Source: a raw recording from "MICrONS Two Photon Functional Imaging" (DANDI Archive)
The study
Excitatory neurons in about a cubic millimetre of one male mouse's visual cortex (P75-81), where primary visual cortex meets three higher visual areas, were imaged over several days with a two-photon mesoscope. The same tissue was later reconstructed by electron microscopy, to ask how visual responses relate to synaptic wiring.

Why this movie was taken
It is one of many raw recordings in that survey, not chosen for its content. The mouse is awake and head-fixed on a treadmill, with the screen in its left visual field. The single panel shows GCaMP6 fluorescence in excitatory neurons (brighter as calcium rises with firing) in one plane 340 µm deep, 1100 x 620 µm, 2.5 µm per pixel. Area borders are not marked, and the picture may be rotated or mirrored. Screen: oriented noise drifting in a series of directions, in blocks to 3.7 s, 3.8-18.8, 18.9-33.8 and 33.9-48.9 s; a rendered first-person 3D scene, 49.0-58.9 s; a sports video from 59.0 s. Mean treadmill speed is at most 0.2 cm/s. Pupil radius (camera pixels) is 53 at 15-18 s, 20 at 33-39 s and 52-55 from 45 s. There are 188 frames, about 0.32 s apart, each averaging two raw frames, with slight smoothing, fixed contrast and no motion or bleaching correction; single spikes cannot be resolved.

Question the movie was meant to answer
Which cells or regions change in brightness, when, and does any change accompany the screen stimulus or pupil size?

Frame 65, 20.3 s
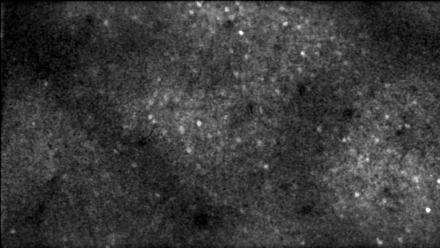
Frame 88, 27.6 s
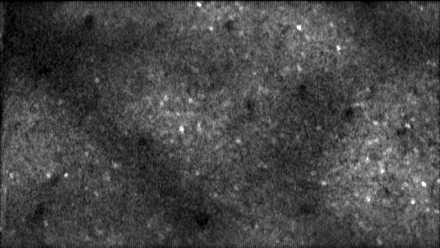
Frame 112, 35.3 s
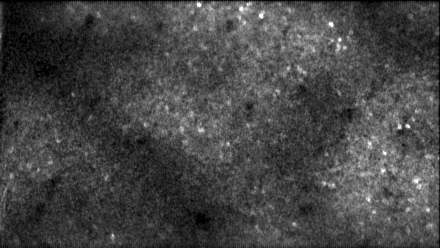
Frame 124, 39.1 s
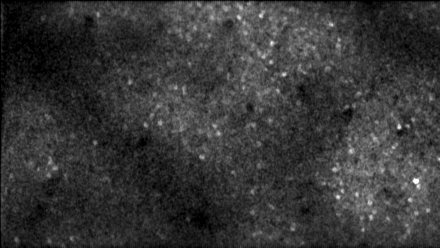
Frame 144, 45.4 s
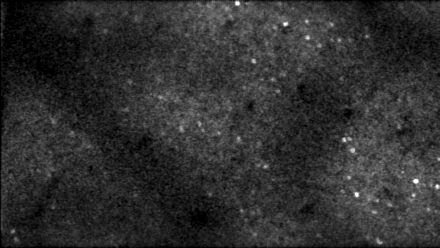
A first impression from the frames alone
Apparently the same sparse, field-wide set of neurons lights at about 15-18 s and again at about 44-47 s, both near maximal pupil during noise. Seen, matched by eye against fixed vessels: the edge-patch inner-border cells, the lower soma and the cell at the extreme edge are bright at 15.2-18.4 s. They are largely weak or absent between about 25 and 35 s and return at 43.8-47.3 s. Outside the close-up, similar positions in the upper patch, central patch, shadow band and far lower corner look bright at both 16.8 and 45.4 s. The notes treat these as two separate episodes of sparse activity and do not say that the membership repeats. Inference: arousal may select a particular ensemble while neuropil is withdrawn, rather than merely thinning activity. The main alternative is a recurring noise direction: the lag of about 29-30 s is close to two noise blocks, so both episodes fall 11-14 s into their blocks. Against a full stimulus repeat, other pairs at that lag (such as 8.3 and 38.7 s) look different. Against a pure pupil code, the border group fades by about 48 s and does not dominate the scene while the pupil stays wide. Some members also fire at other pupil sizes; the lower soma is already bright at 3-12 s.

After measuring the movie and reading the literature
Some neurons relit together thirty seconds later
In one minute of recording from a mouse's visual cortex, 15 of the 61 nerve cells bright when the pupil was first wide were bright again about 29 seconds later when it was widening again, where about 3 would be expected by chance, but what brought them back is unknown and a second usable recording did not show it.

The tests that would name a cause cannot be run here: the order of noise directions and the depth of focus were not available, and there are only two dilations. The one other movie that could test a wide-pupil ensemble came out against it: its two wide-pupil periods share 2 active cells of 140 and 22, with 3.4 expected.

What is seen is a partial repeat. In the reader's own windows, 61 of 781 putative cells are active at 15-18.5 s and 42 at 43.8-47.3 s; 15 are in both, against 3.3 expected. Windows at 22-32.5 s share only 5-8 of those later cells, against about 4. Counting signal rises, 16 cells recur of 54 and 46, against 3.2, the largest overlap in the clip and beyond 1,000 shifted versions. Most named cells follow this. But at least 70% of first-episode cells do not return, 8-11.5 s shares 14 cells too, and the score depends on window and threshold: with 7-s windows, 6% of other pairs score higher. 'The same set' is too strong.

Could the processing have made it? Frame averaging and light smoothing act equally at all times and cannot choose cells, though they hide single spikes. Lower noise in dim frames was corrected for and the overlap stayed (z=6.0). Lateral motion is small, but regressing it out lowered the score to 3.8 in an ambiguous test. A focus change with dilation is untested. Spots without detected cells show the same slow similarity (r=0.21) and the same pupil coupling in three movies, so dim neuropil or optics explains that part.

Among causes, pupil size alone fails: the scene, with the pupil fully wide, shares no more cells than expected (10-16 vs 11-12), and 9 of 16 repeaters have an onset before 11 s. Direction alone fits poorly: every block holds all 16 directions, yet only 4 of 16 have an onset in the intervening block. An exact seed repeat is unlikely. A response to some noise feature, favoured by arousal, is what remains; that is inference.

State-linked similarity of visual-cortex activity is known across many mice (PMC9481246). The source passages read do not report this episode. What is left is one instance in one plane. More dilations from the same 84-minute scan, with the direction log, would decide it.

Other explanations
1. Recurring noise direction alone (about 20%). For: onset lags of the 16 are 26-32 s, near two 15-s blocks. Against: each block contains all 16 directions, yet only 4 of 16 have an onset in the intervening block, at most 2 within any 5 s. The order and timing of directions could not be checked. An exact seed repeat is unlikely: seeds repeat once in each half of the scan and these blocks are 30 s apart in its first third.

2. Dilation-locked optical or contrast change (about 25% as main cause; probably contributes). For: spots without cells show the same slow similarity; x shifts reach -0.3 px near 12 and 43-45 s; some members have slow plateaus; regressing out shifts cut the key pair to z=3.8, though it raised other pairs, so the control is ambiguous. Against: named somata change by 5-17 SD and correcting for noise in dim frames left the overlap at z=6.0. Absence of onsets at background spots is weak evidence, because those spots were chosen for having no peak.

3. Habitually active cells, chance and post hoc windows (about 15%). For: sensitivity to window width and threshold, other pairs up to z=4.6. Against: shift nulls keep each cell's own events; event-matched permutation gives 8.1 vs 24.

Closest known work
PMC9481246 (opened in passages): nearest. Mouse visual cortex population similarity falls as pupil difference grows, and behaviour modulates units independently and heterogeneously, so some similarity persists even if stimulus-evoked parts differ. Same: recurrence of a population pattern with state. Different: Neuropixels spikes, repeats over more than an hour, many mice. Left as new: only one instance, 15 of 61 somata in one MICrONS plane recurring at two dilations about 29 s apart, cause unknown.

PMC8376248 (opened in passages): layer 2/3 ensembles recur over weeks in spontaneous and evoked activity; no pupil match in the passages returned.

PMC8853659 (opened in passages): diverse pupil-cortex coupling, human MEG.

PMC5883328 (abstract only): arousal effects differ among mouse sensory areas.

PMC6525101: not in the open collection.

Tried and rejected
- Mean-amplitude pattern similarity and cycle-to-cycle pupil coupling as evidence for a cell ensemble: rejected, spots without cells do the same.
- Replication at wide pupil in rec_15988227: tested and came out against.
- Lack of background onsets as a strong control: downgraded, the spots were selected for having no peak.
- Vessel contrast as a focus monitor: vessels darken with dim neuropil, so focus and dimming cannot be told apart.
- Time-lag profile: broad plateau at 27-32 s, uninformative.
- Named-cell table in a check (wrong indices) and maximum-similarity null in a check (circular wrap): discarded and redone in checks.

